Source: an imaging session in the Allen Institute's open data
# Inhibitory neurons in visual cortex keep signalling a grating long after it has stopped changing

A motionless pattern might be expected to fade from the visual cortex within a second or two. In the inhibitory neurons of this mouse it did not. Six seconds after a grating appeared, they still signalled its orientation and, it seems, the placement of its black and white stripes. When the animal sat still, each new grating produced a burst, then a lull, and then a slow climb in the cells that preferred it.

The mouse was a beginner that ignored most of its task. Its inhibitory cells followed the screen regardless. Their overall level, however, was set mainly by the animal's own state: a shuffle of the feet or an unearned drop of water raised it far more than a change of grating did.

## The circuit and the experiment

Inhibitory neurons are the minority of cortical cells that release GABA and limit the firing of their neighbours. Parvalbumin (PV) cells mainly inhibit the cell bodies of excitatory neurons, somatostatin (SST) cells inhibit their dendrites, and VIP cells mainly inhibit other inhibitory cells. Layer 1 has further types. Here all classes carried the calcium indicator jGCaMP8s, so no cell's class is known, and excitatory cells were invisible.

The recording covers one hour in the primary visual cortex of a four-month-old male mouse. Eight planes, each 400 µm wide, were imaged about 11 times a second at depths from 36 to 306 µm, roughly layer 1 to the bottom of layer 2/3. They held 571 cells after 59 probable duplicates between planes were set aside. Activity is given as ΔF/F, the percentage rise in fluorescence above a cell's baseline.

In this early training stage a static, full-screen, black-and-white grating stays on without blank intervals (Garrett et al., 2020, eLife), so gratings can be compared only with one another. It turned by 90° on 332 occasions, after a median of 8.7 s. A lick within a second earned water, except on 26 changes when water came free. There were two horizontal and two vertical gratings. The members of each pair differ by a half turn, which should exchange the black and white stripes. Both this exchange and the labels horizontal and vertical are inferred from the recorded angles.

The mouse caught 41 of 306 changes, with a median delay of 0.55 s. Its habit of spontaneous licking would have yielded 16 to 19, so it had probably begun to learn, although its hit rate (13%) was not reliably above its rate on trials with no change (3 of 46). It worked in spells, catching 40 of 112 changes that came within 15 s of a lick and only 1 of the other 194. It shuffled on its wheel but never ran.

## 1. Activity for a motionless grating persists and climbs

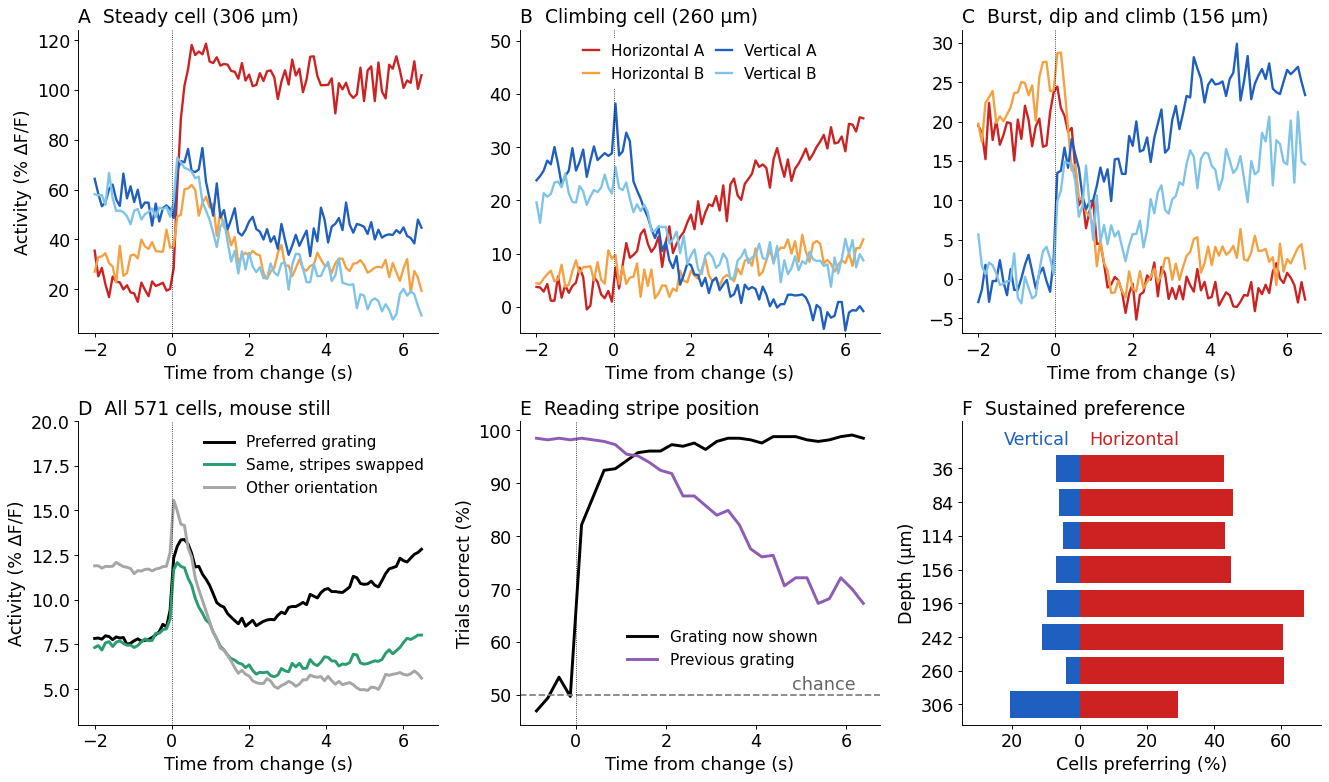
*A–C: three strongly selective cells. The two versions of each orientation differ in stripe position. D: the population, with each cell's preference taken from separate trials. E: how often the population identifies stripe position. F: orientation preference by depth.*

Between 3 and 6.5 s after a change, 454 of the 571 cells (80%) still distinguished among the four gratings, after allowing for movement, licking and reward. Some stepped to a plateau. Others climbed for six seconds, or burst, dipped and climbed again.

On the 152 trials in which the mouse neither moved nor licked, cells viewing their preferred grating rose from an average of 8.8% ΔF/F at 2 s to 12.1% at 6 s, or to 10.6% if preference was judged from early activity instead of late. The direction was upward in 77% of cells. With the other orientation on the screen, the same cells stayed flat at 5.8%. On the 25 occasions when a grating stayed for over 20 s, the preference was still present at 15–20 s (23% against 15%).

Calcium accumulates, so fluorescence understates the opening burst relative to what follows. Firing estimated from the fluorescence was highest in that burst, fell to about 40% of it at 2 s and recovered to about 70% by 6 s. Some of this recovery occurred under the other orientation too. When trials with movement and reward were included, estimated firing was nearly level from 2 s onward. Persistence is therefore the firm result, and the climb belongs mainly to the quiet animal.

Other work, using drifting or reversing gratings, offers two candidate mechanisms. PV and VIP cells grow more active over seconds of high-contrast stimulation, while most SST cells decline (Heintz et al., 2022, Nature Communications). SST cells, on the other hand, are recruited by gratings that have become familiar over days (Hayden et al., 2021, Journal of Neuroscience). This session cannot choose between them. One guess at the function is that inhibition matched to the standing image cancels it, leaving excitatory cells free to report the next change.

## 2. The cells signal where the stripes lie

In anaesthetised mice, PV and VIP cells have broad tuning and overlapping responses to light and dark (Mesik et al., 2015, Frontiers in Neural Circuits). Such cells should care little if black and white stripes trade places. Yet the sustained activity of 376 cells (66%) distinguished the two versions of at least one orientation. With stimulus times shifted at random, no more than five did. Among the selective cells the median difference was 7.6% ΔF/F.

The population identified which version was showing on 82% of held-out trials in the first quarter second, and on 99% at 4–6.5 s, where chance is 50%. That gain may largely reflect accumulating calcium, since estimated firing was not consistently more informative at 6 s than at the onset. Accuracy was equally high when the mouse was still. Any single plane gave 89–98%, including the one in layer 1. The pattern was also stable: as it stood in the first 20 minutes, it identified 99% of gratings in the last 20.

The preference belonged mostly to individual cells. For the horizontal pair, selective neighbours within 50 µm preferred opposite versions 45% of the time, almost as often as cells more than 200 µm apart (48%). The neuropil, the mesh of inhibitory axons and dendrites around them, instead showed a smooth gradient across the field. Subtracting its signal in full left 374 selective cells.

The likely explanation is that each cell receives a slightly unbalanced mixture of inputs driven by light and by dark at its own spot in the visual field. The signal could therefore reflect local brightness as much as pattern. The neuropil gradient might be an imprint of the stripes on the cortical map of space, but it ran in similar directions for both orientations, which a simple imprint would not do.

The previous grating also left a trace. Its stripe position could be identified on about 70% of trials 6 s after it had gone. Slowly clearing calcium could account for this, so it is not evidence of memory.

## 3. Horizontal stripes recruit more lasting inhibitory activity

The cells did not divide evenly between the orientations. In the sustained period 281 preferred horizontal and 48 preferred vertical, a ratio of almost six to one. Mean activity was 14.2% ΔF/F under horizontal stripes and 10.7% under vertical ones. In the still mouse it was 8.7% against 5.7%. The opening bursts were more alike, at 4.1% and 3.6% above the preceding level.

The neuropil favoured horizontal at every depth, but it does not account for the bias: with its signal fully subtracted, the count was 243 to 66. Reward is an unlikely cause, since the mouse caught 20 changes to horizontal and 21 to vertical. The deepest plane was the exception, with a nearly even split of 17 cells to 12.

Inhibitory cells pool input from many neighbours, so a modest bias among local excitatory cells could become a majority preference among them. A rival explanation lies in the eyes, which were not measured here. Sideways eye movements shift vertical stripes across the retina but leave horizontal ones in place. If the slow climb needs a steady image, horizontal stripes would gain from that alone, although the few cells that preferred vertical climbed just as far. Either way, the two stimuli that the task treats as equivalent leave this patch of cortex in different inhibitory states.

## 4. A change brings a shared burst and then a lull

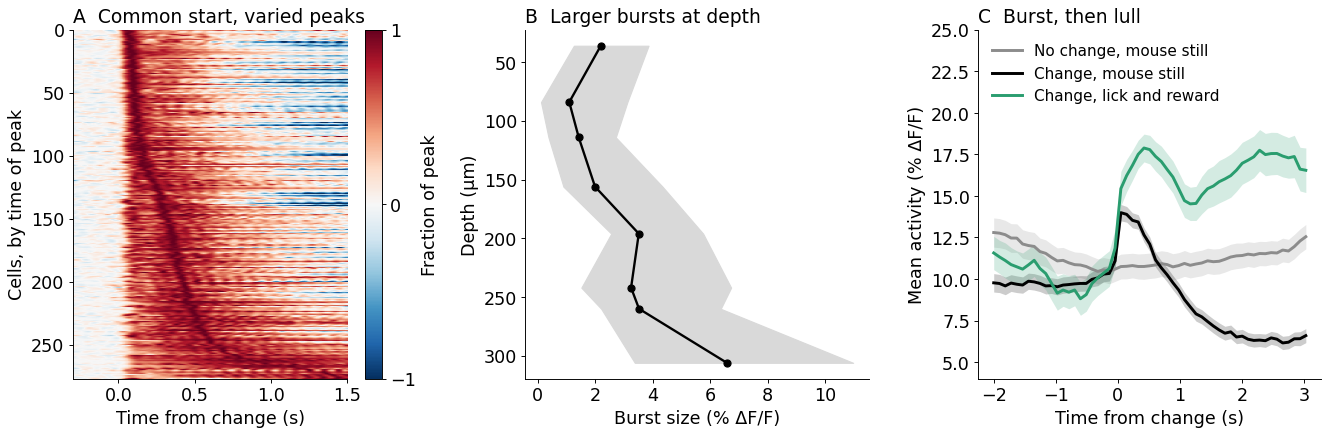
*A: the 277 clearest responders. B: median burst size, with the middle half of cells shaded. C: population means with standard errors.*

Within 0.3 s of a change, 418 cells (73%) became more active and 19 less. They started almost together. Among the 277 clearest responders, four in five reached half their peak between 20 and 100 ms after the logged change, a spread of about one imaging frame. No sequence from deep to superficial could be resolved.

The cells differed more in when they peaked. Of these responders, 36% peaked within 0.15 s and 18% after 0.5 s, and each tended to keep its place in the order on independent trials (rank correlation 0.66). Below layer 1 the burst grew with depth, from a median of 1.5% ΔF/F at 84–156 µm to 6.6% at 306 µm. This fits stronger feedforward drive near layer 4, and resembles the depth gradient reported for visual cortical neurons in general (O'Herron et al., 2020, eNeuro).

Part of the burst may belong to the neuropil. With its signal fully subtracted, which may overcorrect, 48% of cells rose and 15% fell. The median burst then vanished at 84–156 µm but remained 4.4% at 306 µm, so it is firmest in the deeper cells.

If the mouse stayed still, the population then fell below its starting point, from 9.8% before the change to 6.5% at 1.5–3 s. About six cells in ten took part. Equally still moments without a change showed no fall. The lull was deep on leaving a horizontal grating (11.4% to 5.6%) and slight on leaving a vertical one (8.2% to 7.5%), as the horizontal bias would predict.

Part of the lull is probably a handover. Cells that held the old grating let go faster than those preferring the new one build up: the old stripe-position signal halved in about 0.9 s, while the new one took about 2 s to reach half strength. But the fifth of cells with no preference among the gratings dipped too, from 12% to 8%, which points to a shared loss of drive or to active suppression as well. On rewarded trials the lull was replaced by a second rise, to 17%, and with all trials pooled it largely disappeared.

These responses did not wear out over the hour. The mean burst stayed between 3.4% and 3.9% in each third of the session. The horizontal advantage in the still mouse was 2.8, 3.3 and 2.6 percentage points.

## 5. Small movements lift nearly every cell

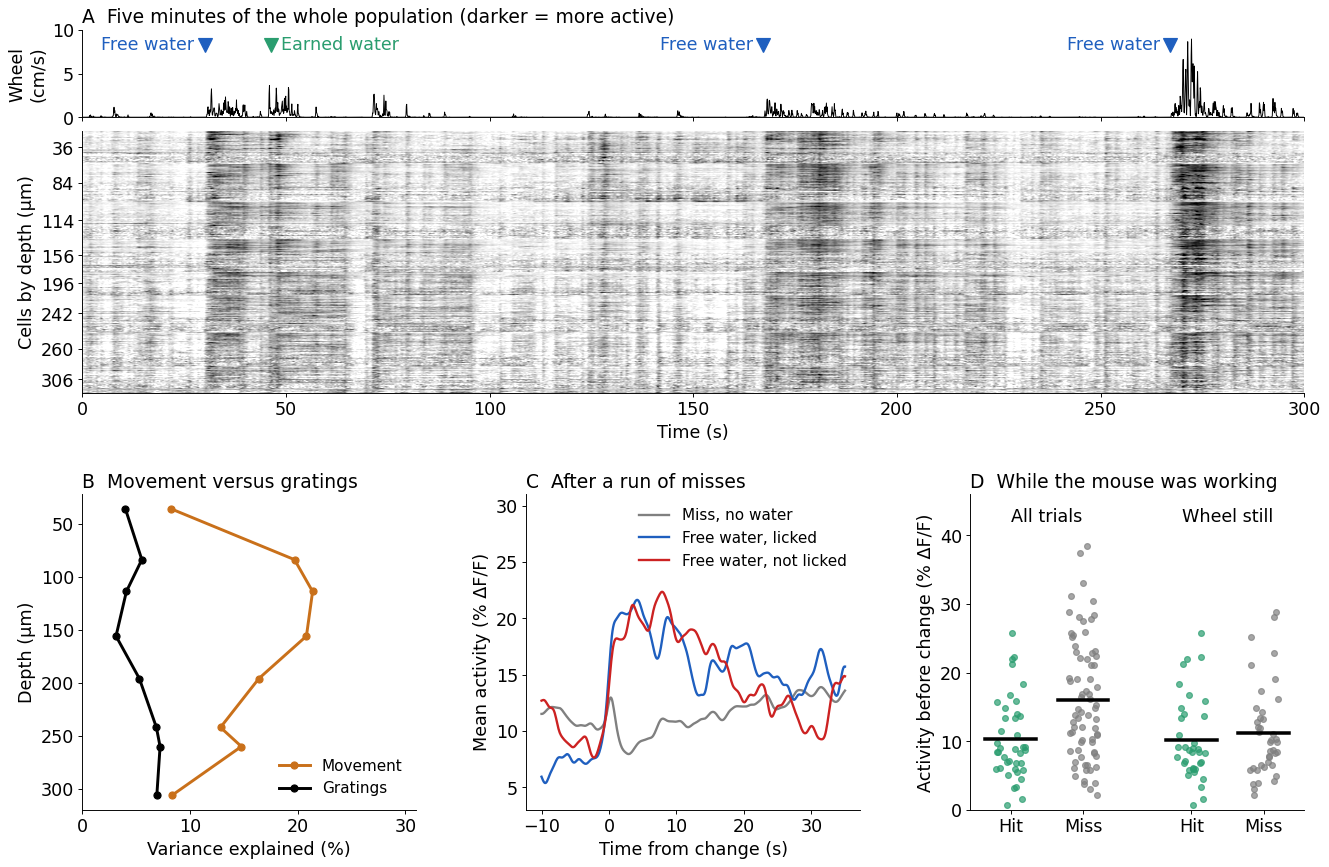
*A: wheel movement and all cells. B: the share of the median cell's fluctuations predicted on held-out data. C: responses to free water; the mouse moved more when it did not lick. D: activity before hits and misses, one dot per trial.*

The wheel moved faster than 1 cm/s for only 9% of the session, and averaged 2 cm/s during those periods. Mean activity was then 28% ΔF/F, against 8% in complete stillness. Even a single brief shuffle took it from 10% to 20%. In all, 514 cells (90%) rose and only 9 fell. The middle 80% of cells gained between 3 and 42 percentage points, and a cell's gain was similar in the two halves of the session (correlation 0.76). Brain motion is an unlikely cause, because it should dim cells as well as brighten them, and 88% still brightened with the neuropil fully subtracted.

Movement dominated most in upper layer 2/3. At 84–156 µm, wheel movement and licking predicted 20% of the median cell's fluctuations, and the gratings 4.5%. At 306 µm the two were nearly equal, at 8% and 7%. Layer 1 cells rose about as far as those just beneath them but followed movement less closely: it predicted only 8% of their fluctuations.

Movement mostly added to the visual signal. It raised activity under the preferred grating from 11% to 29%, and under the other orientation from 5.5% to 21%. The gap between them widened by about half, while the level beneath it nearly quadrupled. The burst did not grow (3.2% after movement, 4.1% after stillness).

Locomotion is known to excite VIP, SST and PV cells alike during visual stimulation (Pakan et al., 2016, eLife). Here the cells needed no real locomotion, which suggests that they follow the arousal that accompanies movement. The close coupling in upper layer 2/3 may reflect the concentration of VIP cells there, but that is a guess.

## 6. Free water rouses the mouse, and the circuit with it

After ten misses in a row, the apparatus delivered a free drop along with a change. This happened 21 times. Mean activity rose from 8.6% to 20% ΔF/F, was still 16% at 10–20 s, and rejoined the level of ordinary misses after roughly 20 s. Compared with other changes late in a run of misses, 417 cells rose and 5 fell. Earned drops, though twice as large, took activity only to 15.5% over the same few seconds.

On ten occasions the mouse made no detected lick for at least five seconds. The cells nevertheless reached 19.5%, against 20.4% when it licked, so drinking does not seem necessary. But the mouse moved more on those occasions, at 1.2 cm/s against 0.5 cm/s. After the three drops that drew neither a lick nor much movement, activity averaged only 5.5%, against 25% after the other seven. Across all 21 drops, the more the mouse moved, the higher the cells went (rank correlation 0.79).

Reward and punishment activate VIP cells across the cortex, in a way that arousal does not fully explain (Szadai et al., 2022, eLife). The response here looks less specific. The cells most raised by free water were those most raised by movement (rank correlation 0.83), and wheel movement accounted for about 60% of the effect. The delivery, perhaps through the sound of the valve, probably alerts the whole animal. The remainder could be a reinforcement signal, or simply arousal that the wheel does not register.

## 7. Quiet inhibitory cells precede a hit because the mouse is still

During working spells, the population was quieter in the two seconds before a hit than before a miss: 10.3% against 16.0% ΔF/F, over 40 and 72 trials. It is tempting to conclude that low inhibition helps the cortex see the change.

Two observations argue against this. When the wheel was still, the difference all but vanished (10.2% against 11.2%). The same quiet also preceded licks made with no change on the screen (10.1%, against 16.2% when no lick followed). The cells were reflecting a mouse that pauses before it licks.

The burst was somewhat larger on hits than on misses, 5.0% against 3.5%, but not reliably so once the mouse's first movements after the change were allowed for. It was also 3.5% during the long stretches when the mouse had stopped working. At this stage of learning, these cells register the change whether or not the animal acts on it. Its many misses are unlikely to arise because the signal failed to reach visual cortex.

## What this adds up to

In this one patch of cortex, in one mouse, the inhibitory population carried three signals at once. A brief burst marked each change and was strongest at depth. A slow, cell-specific pattern identified the standing grating for as long as it could be followed, and favoured horizontal stripes. A large common rise followed the animal's movements, and presumably its arousal, most closely in upper layer 2/3.

The slow pattern is the least expected of the three, and briefly flashed stimuli would not reveal it. Which cell classes carry it, whether it depends on familiarity with the gratings, and whether it actually quiets excitatory cells all remain open.

